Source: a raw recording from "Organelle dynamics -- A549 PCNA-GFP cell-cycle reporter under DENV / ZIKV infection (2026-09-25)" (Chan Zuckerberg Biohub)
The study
Live A549 human lung adenocarcinoma cells, endogenously tagged with PCNA-GFP, were left uninfected (well C2) or infected with Dengue virus (C3) or Zika virus (C4), each at MOI 5, with 70,000 cells seeded per well. They were filmed in 3D on a correlative label-free and light-sheet microscope. PCNA marks DNA replication foci and serves as a cell-cycle (S-phase) reporter.

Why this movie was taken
It is one of 33 fields from the Zika well, part of a collection for comparing organelle and cell-cycle dynamics across conditions; it was not chosen for what it shows. Left panel: PCNA fluorescence in white, a projection that may not span the full cell depth, with gamma 0.55 and fixed contrast; the brightest parts can saturate. Right panel: label-free phase of the same field, one plane. There are 91 frames, 30 min apart, from 3 h to 48 h after infection, at 0.227 µm per pixel. No channel reports which cells are infected. Bleaching, drift and focus are uncorrected. Fields of one well can overlap, so they are not independent replicates.

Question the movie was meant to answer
In a well given Zika virus, how do PCNA signal, cell-cycle behaviour and cell appearance behave over time, and does anything differ from uninfected or Dengue wells?

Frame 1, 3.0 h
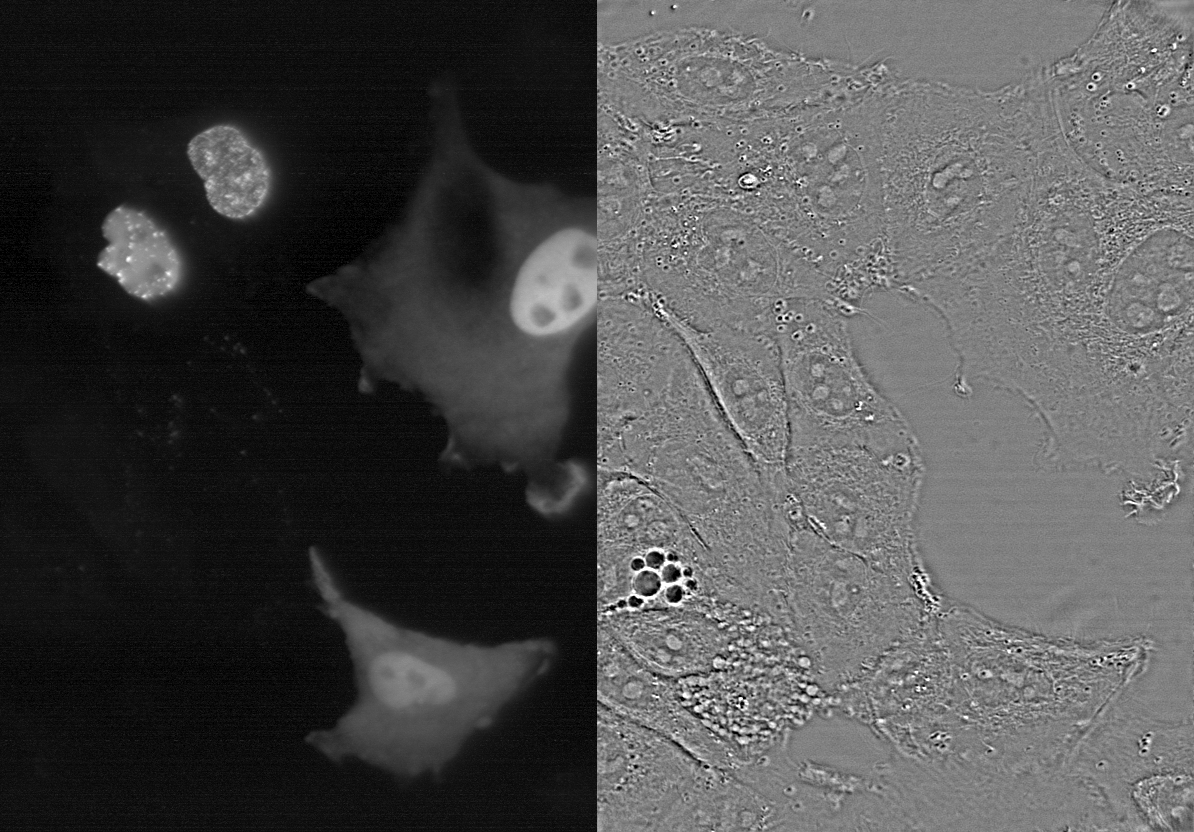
These A549 cells form a spread epithelial sheet beside cell-free gaps, and they carry PCNA, the sliding clamp that holds DNA polymerase on its template, fused to GFP. PCNA gathers at replication factories in S phase and is spread through the nucleoplasm in G1 and G2, so its pattern reports cell-cycle stage. Zika, an RNA virus, copies its genome on remodelled ER membranes in the cytoplasm, and the experiment asks whether this disturbs the cycle or the cell's organelles.

Two neighbouring nuclei are replicating DNA now. One has dense foci throughout and along its rim, suggesting mid S phase or later; the other has fewer, larger foci, as in late S. Two other cells have smooth nuclear PCNA-GFP with dark nucleoli, so they show no active replication, but GFP also fills their cytoplasm. That is unusual for PCNA and may mean a mislocalised or cleaved fusion, so I would read their cycle stage cautiously. Most cells in phase have no clear GFP, so the reporter covers only a minority.

Phase shows flat cells with intact nuclei and nucleoli. One cell holds large round droplets or vacuoles and a neighbouring one is packed with vesicles. At 3 h, both are probably too early to be Zika effects, and infection itself is unmarked.

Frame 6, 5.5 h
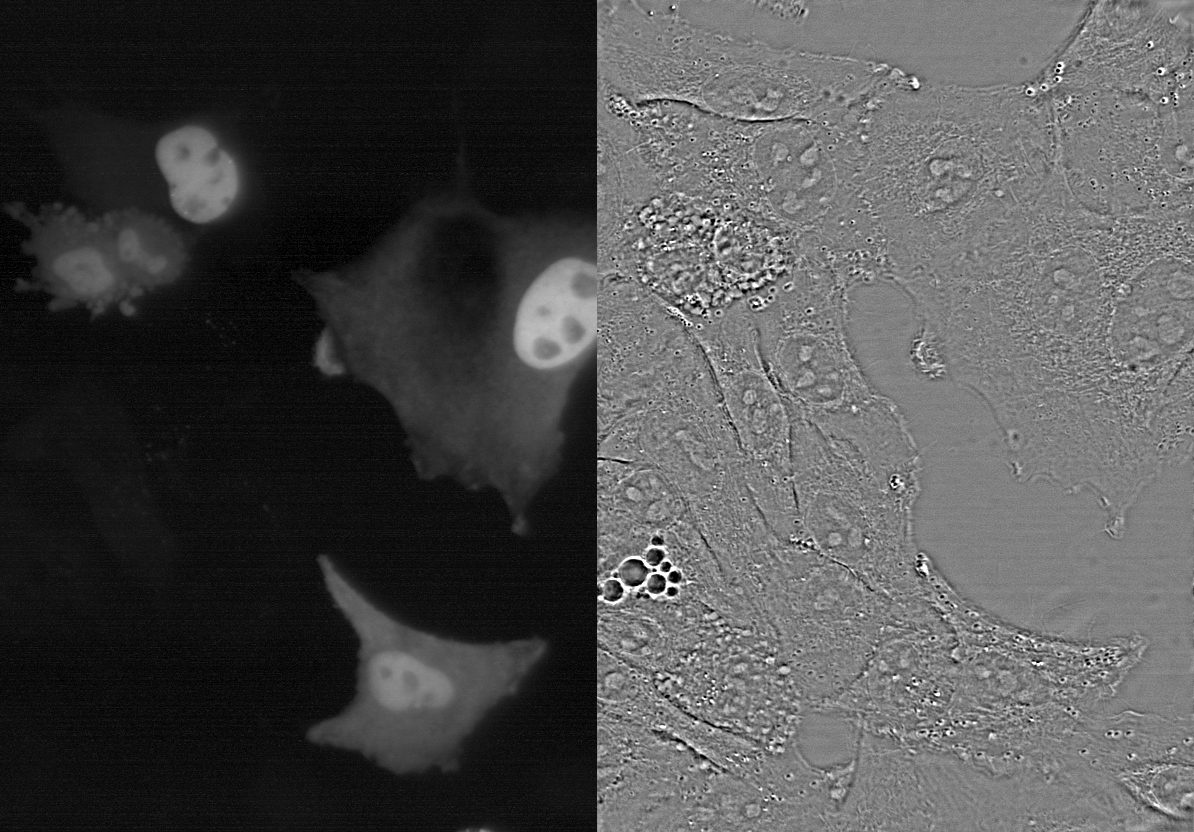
Two PCNA-tagged cells complete DNA replication over this interval, and one of them divides. The late-S nucleus loses its foci by 3.5 h, as PCNA is unloaded from finished DNA, and stays smooth through 4.5 h, consistent with a G2 of roughly 1.5 h. By 5.0 h the cell has rounded and pinched into a dumbbell with GFP throughout, since envelope breakdown frees nuclear PCNA. By 5.5 h two daughter nuclei are concentrating PCNA again, while their blebbed margins respread.

Its neighbour passes through late S and leaves it: the foci coarsen and brighten until 4.5 h, thin to a few by 5.0 h and are nearly gone by 5.5 h.

The two cells with cytoplasmic GFP show no foci, though the larger keeps ruffling its edge. The vesicle-packed cell loses much of its coarse texture, perhaps by flattening. S-phase exit and division thus proceed in this Zika well, but these cells' infection status is unknown.

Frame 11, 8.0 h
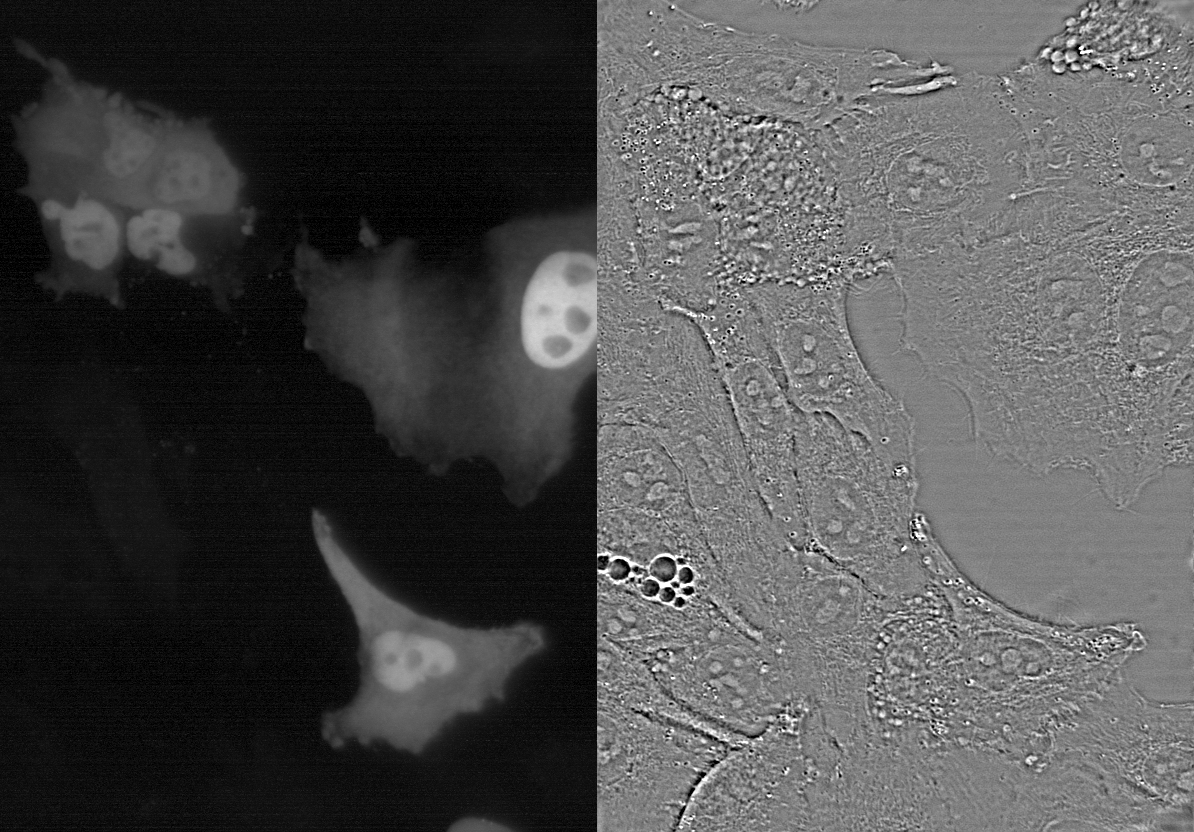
The second PCNA-tagged cell has now followed its neighbour through mitosis. Its nucleus, free of foci by 5.5 h, stays smooth until 6.5 h; at 7.0 h the cell has contracted and GFP fills it, as expected after envelope breakdown. By 7.5 h it is two-lobed and blebbing, and by 8.0 h two faint nuclei are re-forming, so G2 again lasted only about 1.5 h.

The first pair of daughters respreads, and their nuclei enlarge and brighten as they re-import PCNA over some 2 h. With no foci they are probably in early G1. Both nuclei are lobed, and a small GFP body beside one could be a micronucleus or nuclear bleb.

In phase, freshly divided cells are coarsely granular, then smooth out as they flatten, so such texture alone need not indicate infection. A cell near the upper gap rounds at 7.5 h and blebs at 8.0 h, probably also dividing, though early death is possible. The two cells with cytoplasmic GFP still lack foci.

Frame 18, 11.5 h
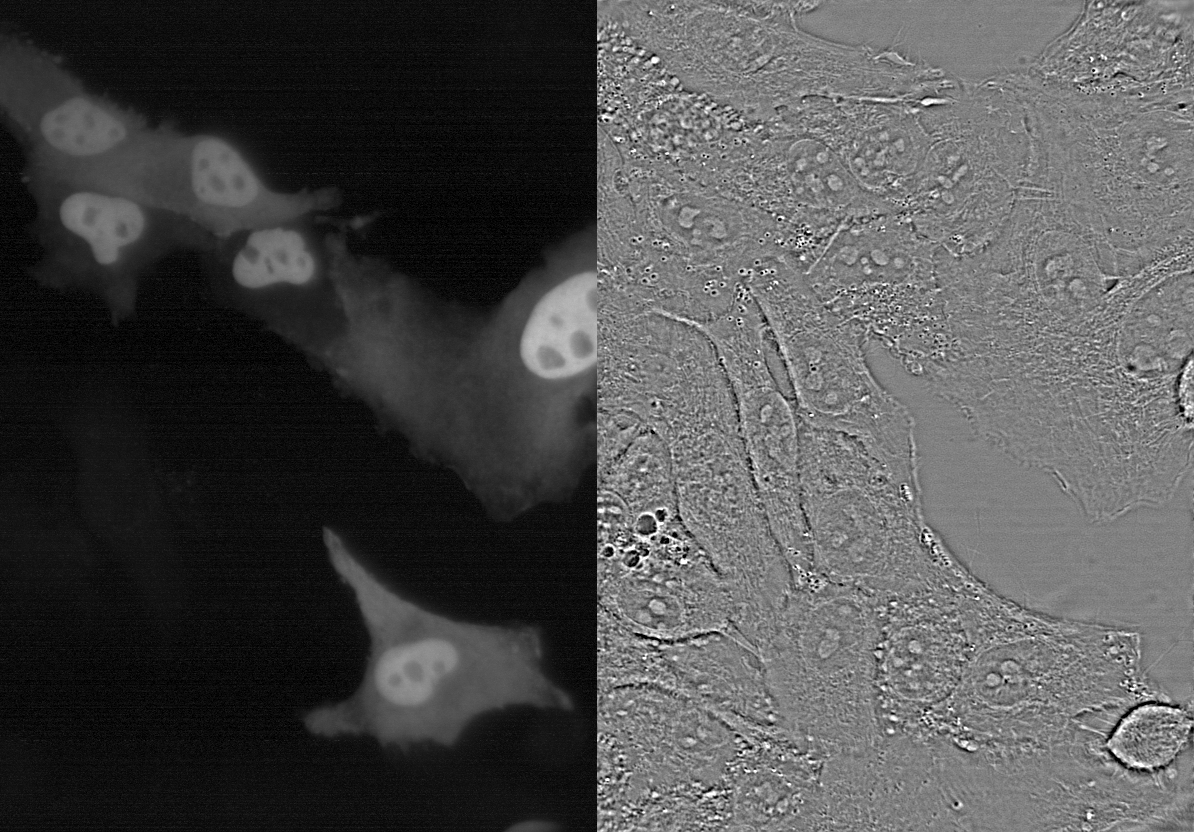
All four PCNA-tagged daughters are now in interphase, probably G1: none shows replication foci, and the younger pair's nuclei enlarge and brighten as they rebuild and re-import PCNA. That pair still keeps much GFP in its cytoplasm about 4 h after division, whereas the older pair's cytoplasm is dim. This could reflect slower import or a different form or level of the fusion, so cytoplasmic GFP alone is not a Zika signature. The older pair's nuclei stay lobed, perhaps a legacy of imperfect nuclear reassembly.

As they respread, daughters crawl toward the large GFP cell, making contact from about 8.5 h and narrowing the gap.

Untagged cells divide too. The droplet-bearing cell appears as two rounded bodies at 10.5 h, then flattens by 11.5 h with two nuclei flanking scattered droplets, so its droplets probably did not block mitosis. Another cell rounds on retraction fibres at 11.0 h, probably for mitosis. The blebbing cell near the upper gap flattens again, arguing against death.

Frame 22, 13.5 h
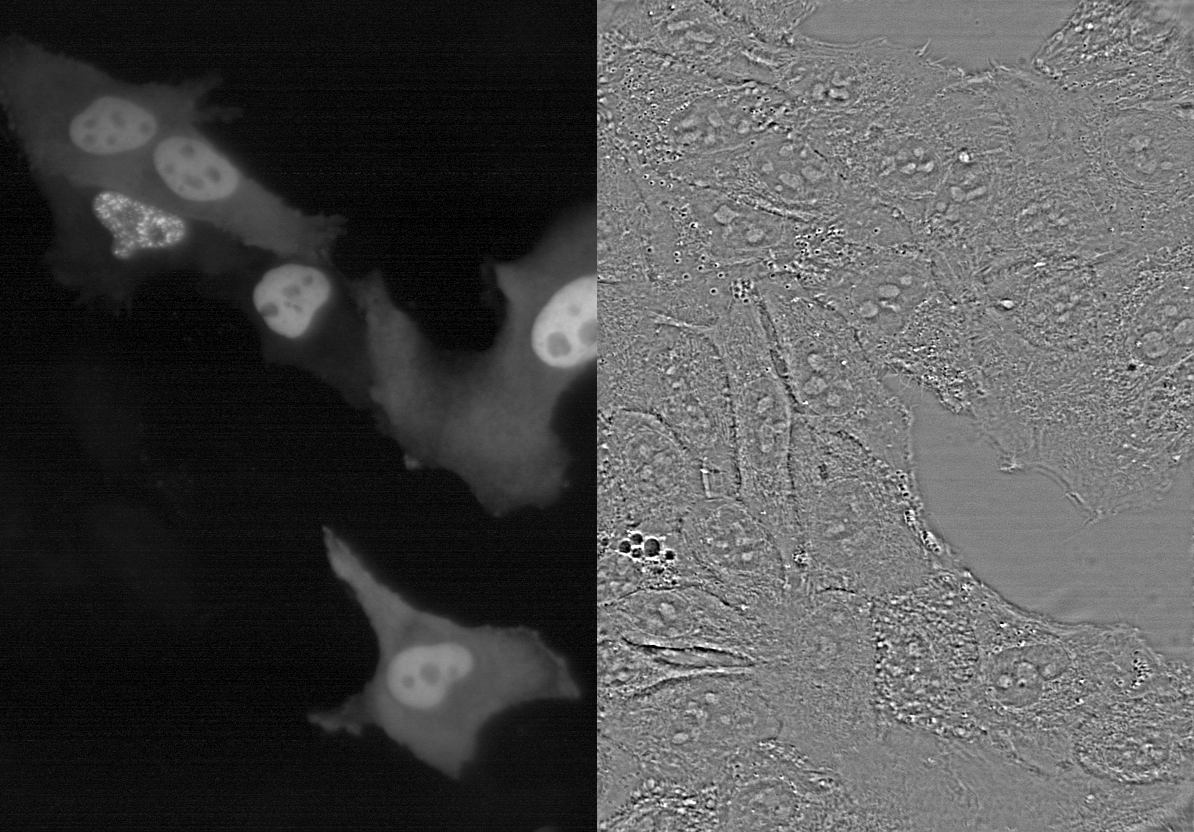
One of the older PCNA-tagged daughters has begun a new round of DNA replication. Its nucleus is smooth at 12.5 h, then at 13.0 h PCNA gathers into many fine foci that are brighter by 13.5 h, as expected when the clamp is loaded at newly firing origins. Born at about 5 h, the cell spent roughly 7.5 to 8 h in G1. Its sister still lacks foci, so the two have diverged in timing, which is common even without virus. The sister's nucleus has become rounder, so its lobing was not permanent; the replicating nucleus remains irregular yet entered S phase. The younger pair shows no foci.

Untagged cells keep dividing: one beside the upper gap becomes two rounded bodies at 12.5 h, and another shows a metaphase plate among retraction fibres, then flattens by 13.0 h, probably after division.

The large GFP cell draws in one margin, leaving a concave edge. S-phase entry and mitosis thus continue at 13 h, though infection of these cells is unconfirmed.

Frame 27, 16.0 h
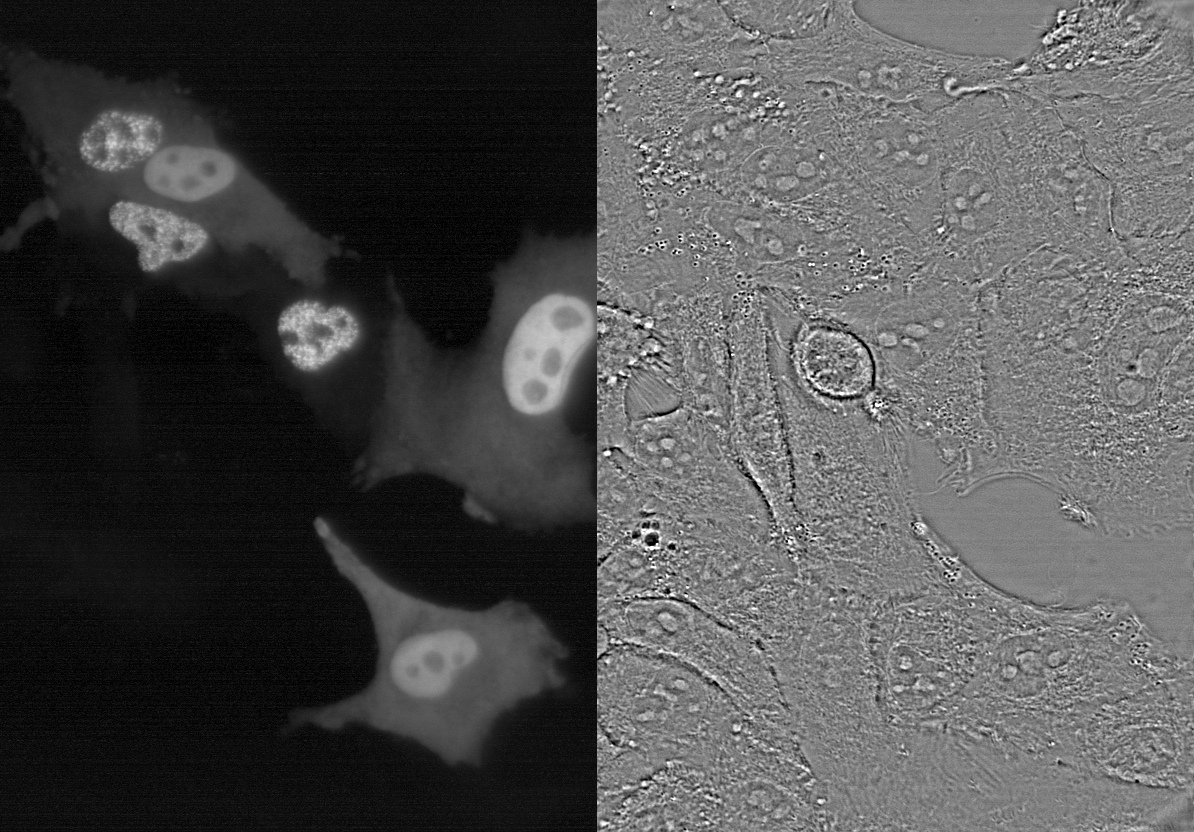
Three of the four PCNA-tagged daughters are now replicating DNA. The older pair's second daughter is smooth at 14.0 h, gains foci at 14.5 h and fills with bright ones by 15.0 h, about 1.5 h behind its sister; its G1 lasted roughly 9 h. One of the younger pair follows at 15.5 h after about 8 h, while its sister stays smooth. The first to start still has many fine foci after 3 h, consistent with early-to-mid S.

The younger daughter loads PCNA despite GFP in its cytoplasm, so that cytoplasmic signal does not mean the fusion cannot load. The two longer-followed cells with cytoplasmic GFP still lack foci after 13 h, so they probably sit in a long or arrested G1 or G2; a link to Zika is only a guess.

The large GFP cell ruffles and advances a margin, helping narrow the gap. Beside it, an untagged cell rounds abruptly at 16.0 h, probably for mitosis, though no plate is clear.

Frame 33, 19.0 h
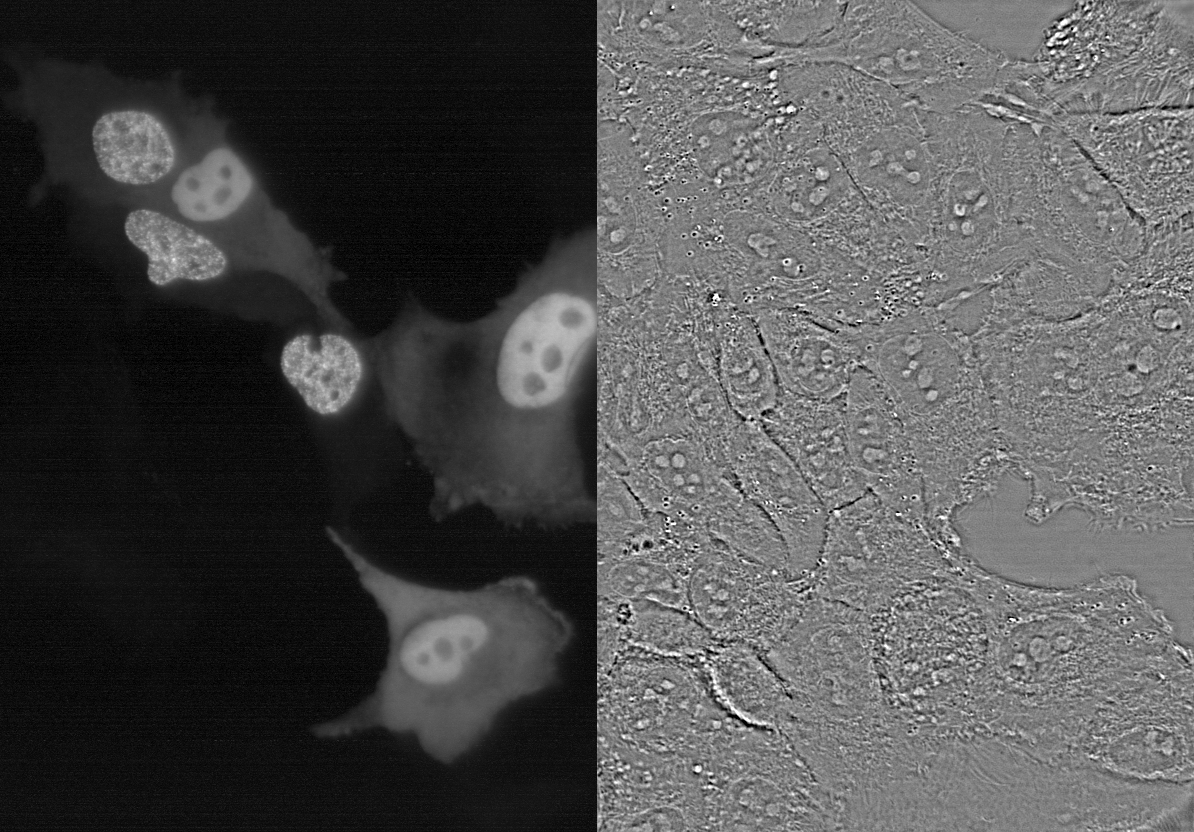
Three of the four PCNA-tagged daughters are still copying their DNA, about 3.5 to 6 h into S phase. Their nuclei keep many small foci and appear fuller as DNA content grows. None has reached the few large foci of late S, so replication continues without an obvious stall. The fourth daughter remains smooth some 11 h after birth, as do the two longer-followed cells with cytoplasmic GFP.

The rounding untagged cell was indeed entering mitosis: by 16.5 h it is two bodies. A neighbour is rounded then and has split by 17.0 h, while a two-lobed body beside them is probably a third division. All flatten by 17.5 h, rebuilding adhesions and interphase nuclei.

Next to the lower gap, one untagged cell remains densely granular, as it has been on and off since about 8 h; the vesicles were less distinct at 16.0 h and are prominent again from 16.5 h. Because this texture first appeared so early and fluctuates, it is a weak sign of viral damage; vesicle build-up, stress or changing cell thickness could each explain it. The large GFP cell ruffles into the gap, narrowing it.

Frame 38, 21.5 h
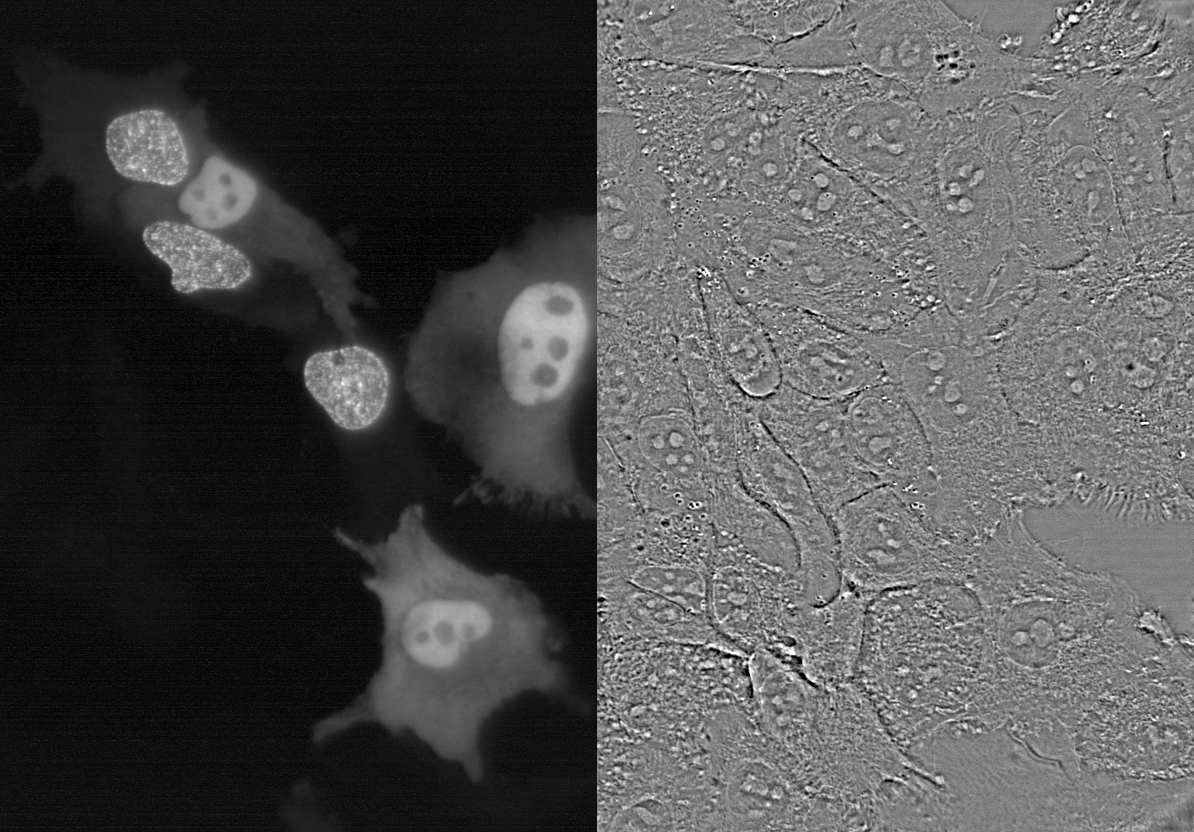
The three replicating daughters have probably moved from early into mid S phase, about 6 to 8.5 h after they first loaded PCNA. Their foci are still numerous, but those at the nuclear rim stand out more by 21.5 h, most clearly in the isolated nucleus. In other mammalian cells, forks move at this stage into the heterochromatin at the nuclear edge and around nucleoli. None shows the few large foci of late S, so replication is slow to finish but not visibly frozen.

The fourth daughter remains smooth about 13.5 h after birth, in a prolonged or arrested G1; a Zika effect cannot be told from ordinary variability. The cell around it still moves, extending a forked process at 20.5 h and withdrawing it by 21.0 h.

The densely granular cell smooths from about 20.5 h, so its texture was at least partly reversible, which weakens the case for progressive viral damage. The large GFP cell pulls in one margin, while the lower one pushes new protrusions toward the gap, which neighbours keep narrowing.

